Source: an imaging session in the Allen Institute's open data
# Inhibitory neurons of visual cortex signal the changes a mouse ignores, and fall quiet when it stops to drink

This mouse had been trained to lick whenever one picture replaced another, and it had a blind spot. Of 34 changes to one particular picture it reported one. Of 35 changes away from that same picture it reported 27. The inhibitory neurons of its primary visual cortex had no such blind spot: their activity gave away 30 of those 34 changes.

What did follow the mouse's bias was something more sustained. More than half of the inhibitory cells, concentrated near the cortical surface, were held down by the stream of pictures, and each picture held them at its own level. The pictures that suppressed them least were those the mouse tended to let pass. The same cells were also depressed for about six seconds after a reward, even while the mouse sprinted. These observations come from one session in one animal, and all are correlations.

## The circuit and the experiment

Other work has divided cortical inhibitory neurons, or interneurons, into a few families. Parvalbumin (PV) cells inhibit the bodies of excitatory neurons and broadly track local activity. Somatostatin (SST) cells inhibit dendrites and favour large, strong stimuli. VIP cells, common in the upper layers, mainly inhibit SST cells and are inhibited by them in return. Neurogliaform cells, prominent in layer 1, supply slow, diffuse inhibition. Here all families carried the same calcium indicator, jGCaMP8s. They could be watched together but not told apart, so every family name attached to a cell below is a guess.

The recording followed 484 interneurons in eight stacked planes, each 400 µm wide, from 46 to 311 µm deep. That spans roughly layer 1 to the bottom of layer 2/3. Each plane was sampled about 11 times a second. Activity is given as fluorescence above a cell's baseline (% ΔF/F), and differences in it as "points".

For an hour, one of eight familiar natural pictures flashed for 0.25 s every 0.75 s, with grey in between. Licking just after the picture changed earned water. On 177 occasions a flash was left out. Five minutes of grey came before and after the task, and a short film was repeated at the end. The mouse, an adult male, reported 154 of 269 changes (57%), typically after 0.58 s, and licked to 6% of ordinary repeats. It ran for 84% of the task and stopped mainly to lick.

## 1. Over half of the interneurons rise when the pictures stop

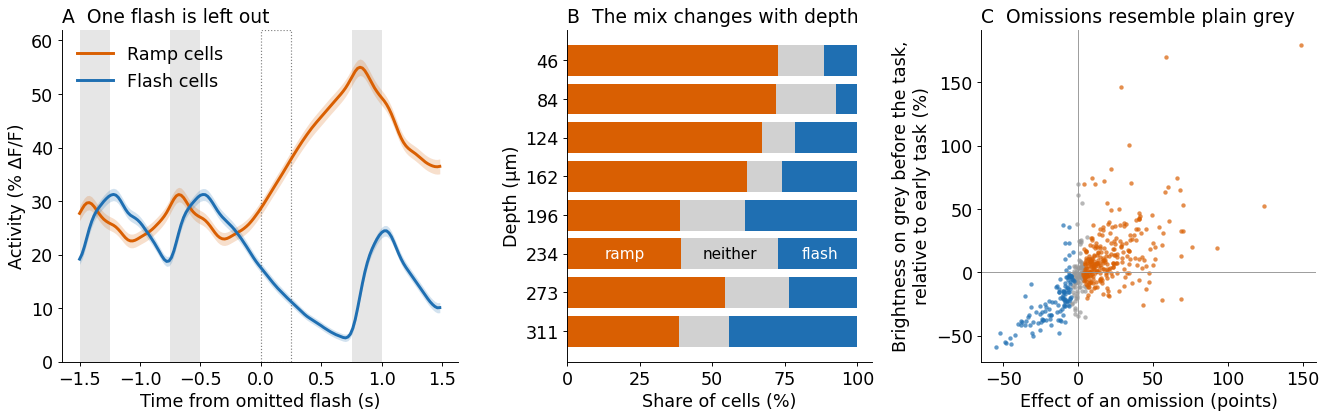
When a flash was left out, the population split (panel A; grey bars mark flashes). In 268 cells (55%), called ramp cells here, activity climbed through the gap by 23 points on average. In 119 cells (25%), called flash cells, activity rose with each picture and sank by 16 points when none came. The rest did neither. These are the two ends of a continuum, but a cell's place on it was very stable: separate halves of the omissions agreed with a correlation of 0.99.

Ramp cells made up 72% of the two shallowest planes and 43% of the four deepest, while flash cells went from 9% to 32% (panel B). Shallow ramps were also larger, with a median of 35 points against 7 to 14 in the deep planes. Running did not explain them: the ramp was 23 points whether the mouse sped up or slowed down during the gap.

The ramp looks more like release from suppression than like surprise. It began 0.3 s before the next flash was due, in every cycle, and passed through the moment of omission without a jump. Moreover, a cell's response to omissions matched how it behaved on the plain grey screen before the task began (rank correlation 0.70; panel C). On that screen the typical ramp cell was 9% brighter than early in the task, and the typical flash cell 23% dimmer. An omission seems to let the circuit start sliding back towards its blank-screen state.

This much agrees with earlier work. VIP cells are suppressed by familiar pictures and ramp during omissions (Garrett et al., 2020, eLife), and spiking in visual cortex ramps uninterrupted through the expected time of a missing flash (Nitzan and Buzsáki, 2025, Science Advances). The shallow ramp cells probably include many VIP cells, and the flash cells many SST cells. But 55% is more than the usual VIP share of interneurons, so other families probably ramp too.

## 2. Each picture sets an inhibitory level, and the level tracks the mouse's bias

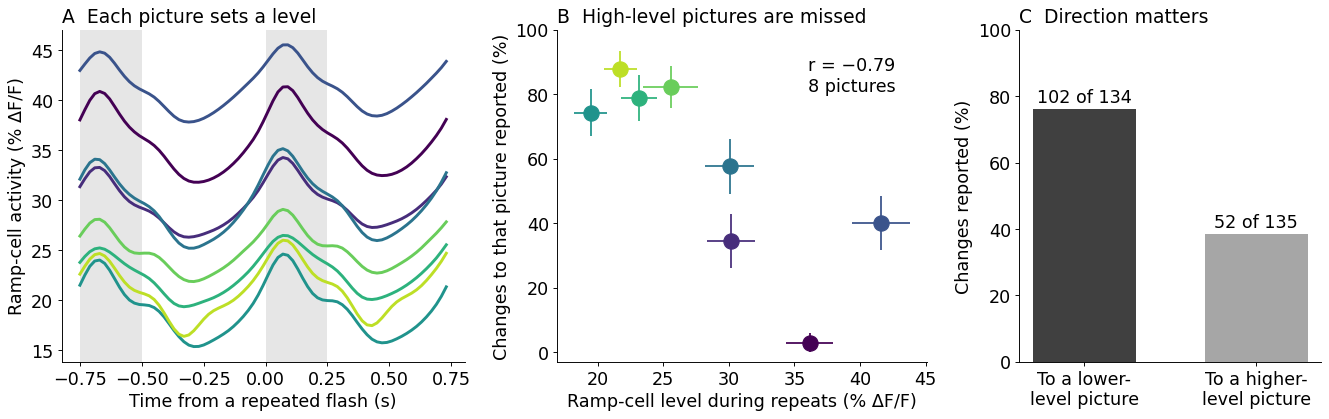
While a picture repeated, the ramp cells settled at a level characteristic of it, from 20% to 42% ΔF/F (panel A; one colour per picture). This spread is as large as the whole omission ramp, and at least twice the ripple caused by individual flashes. After changes that drew no lick, fluorescence had moved 60% of the way to the new level by the second flash and 87% by the fourth. The calcium signal's own decay, about 0.9 s in these cells, can account for this lag: inferred firing reached the new level before the second flash.

The mouse reported between 3% and 88% of changes, depending on the new picture. The higher a picture left the ramp cells, the less often its arrival was reported (r = −0.79 across eight pictures, p = 0.02 against all reorderings; panel B). Nine in ten ramp cells leaned this way individually. The flash cells' level showed no clear relation (r = −0.21). Put in terms of direction, the mouse reported 76% of changes to a picture with a lower ramp-cell level and 39% of changes to one with a higher level (panel C).

The bias extended to repeats. The mouse licked wrongly at 7–10% of repeats of its three best-reported pictures, but at only 2–4% of repeats of its three worst. Some pictures simply invited licking more than others.

There is an obvious rival explanation. Well-reported pictures are followed by reward, and ramp cells are low after reward (finding 4). Yet the relation held more than 10 s after the last reward (r = −0.72), at matched running speed (−0.81), and after allowing jointly for reward, licking, speed and time in the session (−0.73). It was weaker, and no longer significant, using only stretches that began with a missed change (−0.64).

Other results limit the reading. Eight pictures are few for a relation found by exploration, and the most ignored one had only the second-highest level. The new level also emerged mainly in the grey gap, too late to trigger a response that began with braking during the flash.

A common cause is the most plausible account. VIP cells prefer weak stimuli and are suppressed by high contrast (Millman et al., 2020, eLife). My guess is that some pictures are effectively stronger than others, that strong ones suppress the ramp cells more, and that this mouse partly solved the task by licking when the stimulus got stronger. The pictures themselves were not available to test this, and a learned value attached to each picture would fit as well.

The cells' momentary state also carried a little information. For the same pictures and time in the session, ramp cells were 6 ± 2 points higher just before reported changes than before missed ones (4 after allowing for running). This difference was confined to the second half hour and may reflect alertness.

## 3. The change signal survives when the mouse misses

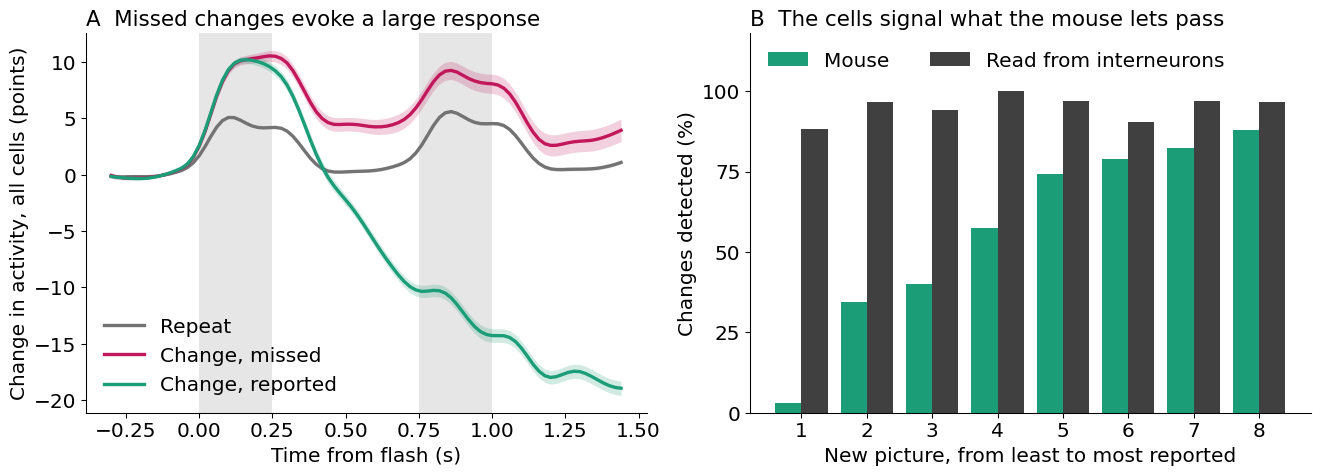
A new picture raised mean interneuron activity by 9.3 points, against 4.2 for the same picture repeated. The enhancement was significant in 65% of cells, and 12% showed the reverse. It lasted a single flash. Across missed changes, where licking does not intrude, successive flashes added 9.7, 3.8, 4.5, 4.6 and 4.8 points.

Reported and missed changes evoked almost the same initial response, 9.0 and 9.7 points (panel A). Allowing for picture, preceding activity and time in the session left a difference of a point or less. The picture that the mouse almost never reported evoked the second-largest change response of the eight.

Single flashes were enough to tell. A weighted sum of the cells' activity during the flash, tested on held-out trials and set to flag 5% of repeats, caught 96% of reported changes and 93% of missed ones (panel B). It caught 27 of the 34 changes to the ignored picture even when it had been built without that picture. The mouse often slowed slightly on misses, but the signal was also present in 39 of the 44 misses on which it kept its pace.

The likely mechanism is picture-specific adaptation in the excitatory cells and synapses that feed the interneurons. A new picture would recruit rested inputs, and cells that pool many inputs would respond more strongly whichever picture it is. This mouse's errors probably arose in how the signal was used, since the signal itself was present in primary visual cortex.

## 4. Stopping for a reward brings a general lull, and ramp cells are slow to leave it

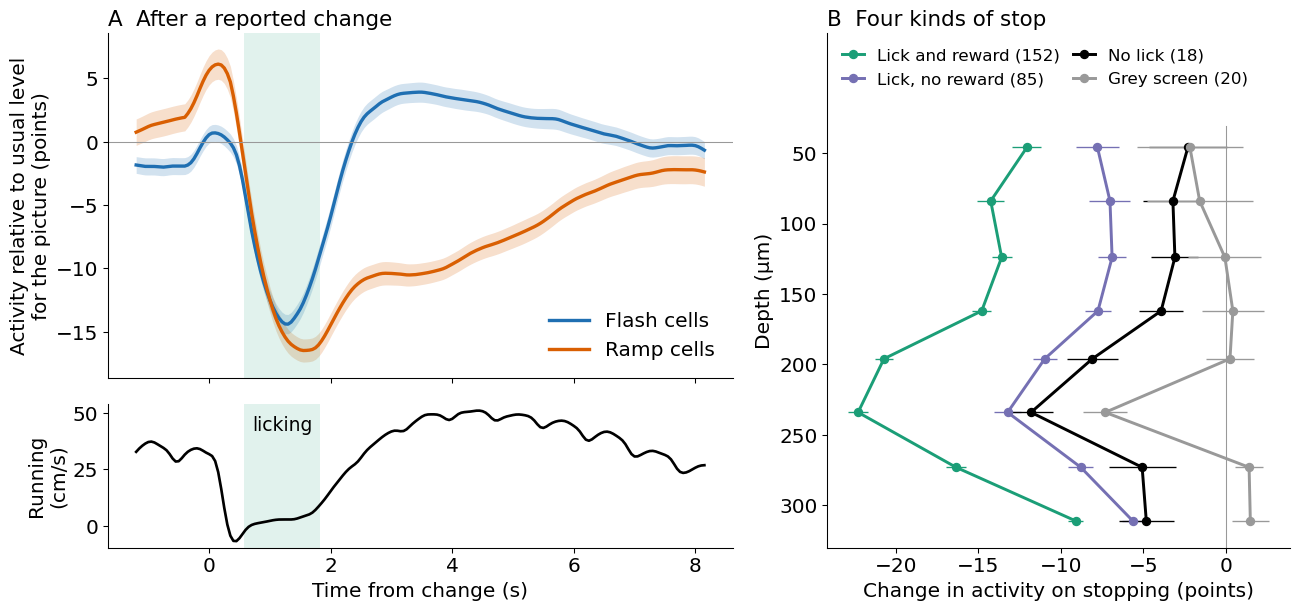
Between 1 and 1.8 s after a reported change, 430 cells (89%) were significantly less active than before it, and only 13 were more active. The population fell by 18 points on average, and it fell on 153 of 154 trials. Missed changes produced no such fall.

Part of this comes from stopping, since the decline began as the mouse braked, before the water arrived. But stops differed in their effects (panel B). In the first second or so, the population lost 16 points when the mouse stopped for a reward, 9 when it stopped and licked in vain, and 6 when it stopped during the task without licking. Rewarded stops lasted about twice as long, but stops over 1.2 s still cost 16 points with reward and 9 without.

Stops during the film, with no licking, cost 12 points, so a large fall does not need reward. It seems to need something on the screen. Stops on grey cost only 1 point overall, with flash cells rising by about 4 points while ramp cells fell by a similar amount. This fits the finding that locomotion raises the activity of PV, SST and VIP cells alike during visual stimulation, with effects that depend on visual context (Pakan et al., 2016, eLife).

The recovery was the unexpected part (panel A). Flash cells came back as soon as running resumed, and overshot. Ramp cells stayed down. From 3 to 5 s after a rewarded change they were 9 ± 2 points lower than after a missed change to the same picture at a similar time in the session, while flash cells were 5 ± 1 points higher. By then the mouse had finished drinking and was running at 48 cm/s, against 31 cm/s after misses. Allowing for speed left 8 points of the deficit. It had shrunk to 3 points at 6–7.5 s and was gone after that.

Running normally excites VIP cells, and so does reward during the early learning of an auditory task (Szadai et al., 2022, eLife). The ramp cells of this trained mouse were ordinarily more active in running than at rest, yet after a reward they stayed low throughout the sprint. Changes never came less than 7.5 s apart, so the cells recovered just as another reward became possible. One guess is that they receive a neuromodulatory or top-down drive related to watchfulness, which lapses when the mouse knows that nothing is coming. Without a measure of the pupil, this cannot be separated from a general dip in arousal.

## 5. Cells near 230 µm are especially tied to locomotion

The effect of stopping peaked in a band of depths. Rewarded stops lowered activity by 12 points at 46 µm, 21 at 196 µm, 22 at 234 µm and 9 at 311 µm. The 234 µm plane fell furthest in all four kinds of stop shown above. On the grey screen it was the only plane to fall clearly, by 7 ± 1 points, with 77% of its cells declining.

Cells at this depth also had a different style of activity. In the two shallowest planes, every cell's fluctuations leaned towards upward bursts. A typical layer 1 cell produced about four large calcium events a minute, each about 77 points high and 1.1 s wide, nearly twice the rate of the population as a whole. At 234 µm, by contrast, 33 of 84 cells leaned mildly towards downward excursions from a plateau, once slow drift was set aside. During steady running only 6 did. These cells seem to fire continuously while the mouse runs, and to pause when it stops.

Sustained firing would suit PV cells, but the depth fits poorly. On a grey screen, their relation to running has been found to be slightly negative in the top 300 µm and positive only deeper (Dipoppa et al., 2018, Neuron), where the effect here had already faded. Brain movement is an unlikely cause, because after rewarded stops the fall kept deepening for almost a second after braking ended and had the same sign in nearly all cells. Still, the grey-screen result rests on one plane and 20 stops.

## 6. Interneurons are broadly tuned and share more across the cortex than down through it

A typical flash cell responded to seven of the eight pictures, and its sparseness was 0.21 on a scale from 0 (equal responses to all) to 1 (a response to only one). Even so, small preferences added up. The population identified the picture on more than 99% of held-out flashes, and on 86% of omissions a full second after the picture had vanished, although lingering calcium may carry much of that trace.

Preferences formed at most a faint map. In the levels that the pictures set, neighbouring cells were no more alike than cells over 300 µm apart (correlation 0.26 for both). In the brief rise to each flash they were somewhat more alike (0.17 against 0.08), perhaps because neighbours view the same part of a picture.

Fluctuations unexplained by picture or behaviour were widely shared. Within a plane, their correlation fell only from 0.22 at 20–50 µm to 0.17 beyond 300 µm. Vertically it halved, from 0.19 within a plane to 0.09 between the top and bottom planes, 265 µm apart, partly because the deepest cells were weakly correlated even with each other (0.12). Discounting the surrounding tissue's signal shrank all these values greatly but kept the contrast between directions.

Ramp cells fluctuated together (0.23) more than flash cells did (0.11), as expected if they share a diffuse input delivered to the upper layers. Evidence that the two groups inhibit each other was mixed. The most extreme ramp and flash cells were weakly opposed (−0.11), but the groups as a whole were not (0.05). Nor did the pictures that most raised flash cells most lower ramp cells. A simple local seesaw between the two does not account for the levels in finding 2.

## 7. Over the hour, behaviour faded and the change signal did not

The mouse reported 73% of changes in the first 20 minutes, 58% in the next and 43% in the last. The interneurons' response to a change barely moved: 9.5, 9.5 and 9.0 points. This again suggests that the failures lay beyond the sensory signal, perhaps in waning thirst.

Meanwhile the omission ramp grew from 19 to 26 points, and 84% of cells became brighter, by a median of 20% between the early and late task. The brightening could account for about half of the ramp's growth. Rarer rewards do not explain it, since cells were also 25% brighter on the second grey screen than on the first. The focal planes drifted by only about 2 µm at most, so inhibitory activity may truly have risen. However, the brightening was about twice as large in the deeper four planes as in the upper four, which probably used a different beam, so part of it may be optical.

## What the session suggests

In this mouse, upper-layer inhibition carried two kinds of message. A brief one, shared by most cells, said that the picture was new, and said so whether or not the animal acted. A sustained one, clearest in the shallow ramp cells, reflected which picture was being shown and whether a reward had just been collected. It was the sustained message that lined up with the mouse's habits. Whether it shapes those habits or merely shares their causes would take identified cell types, more animals and a manipulation to decide.

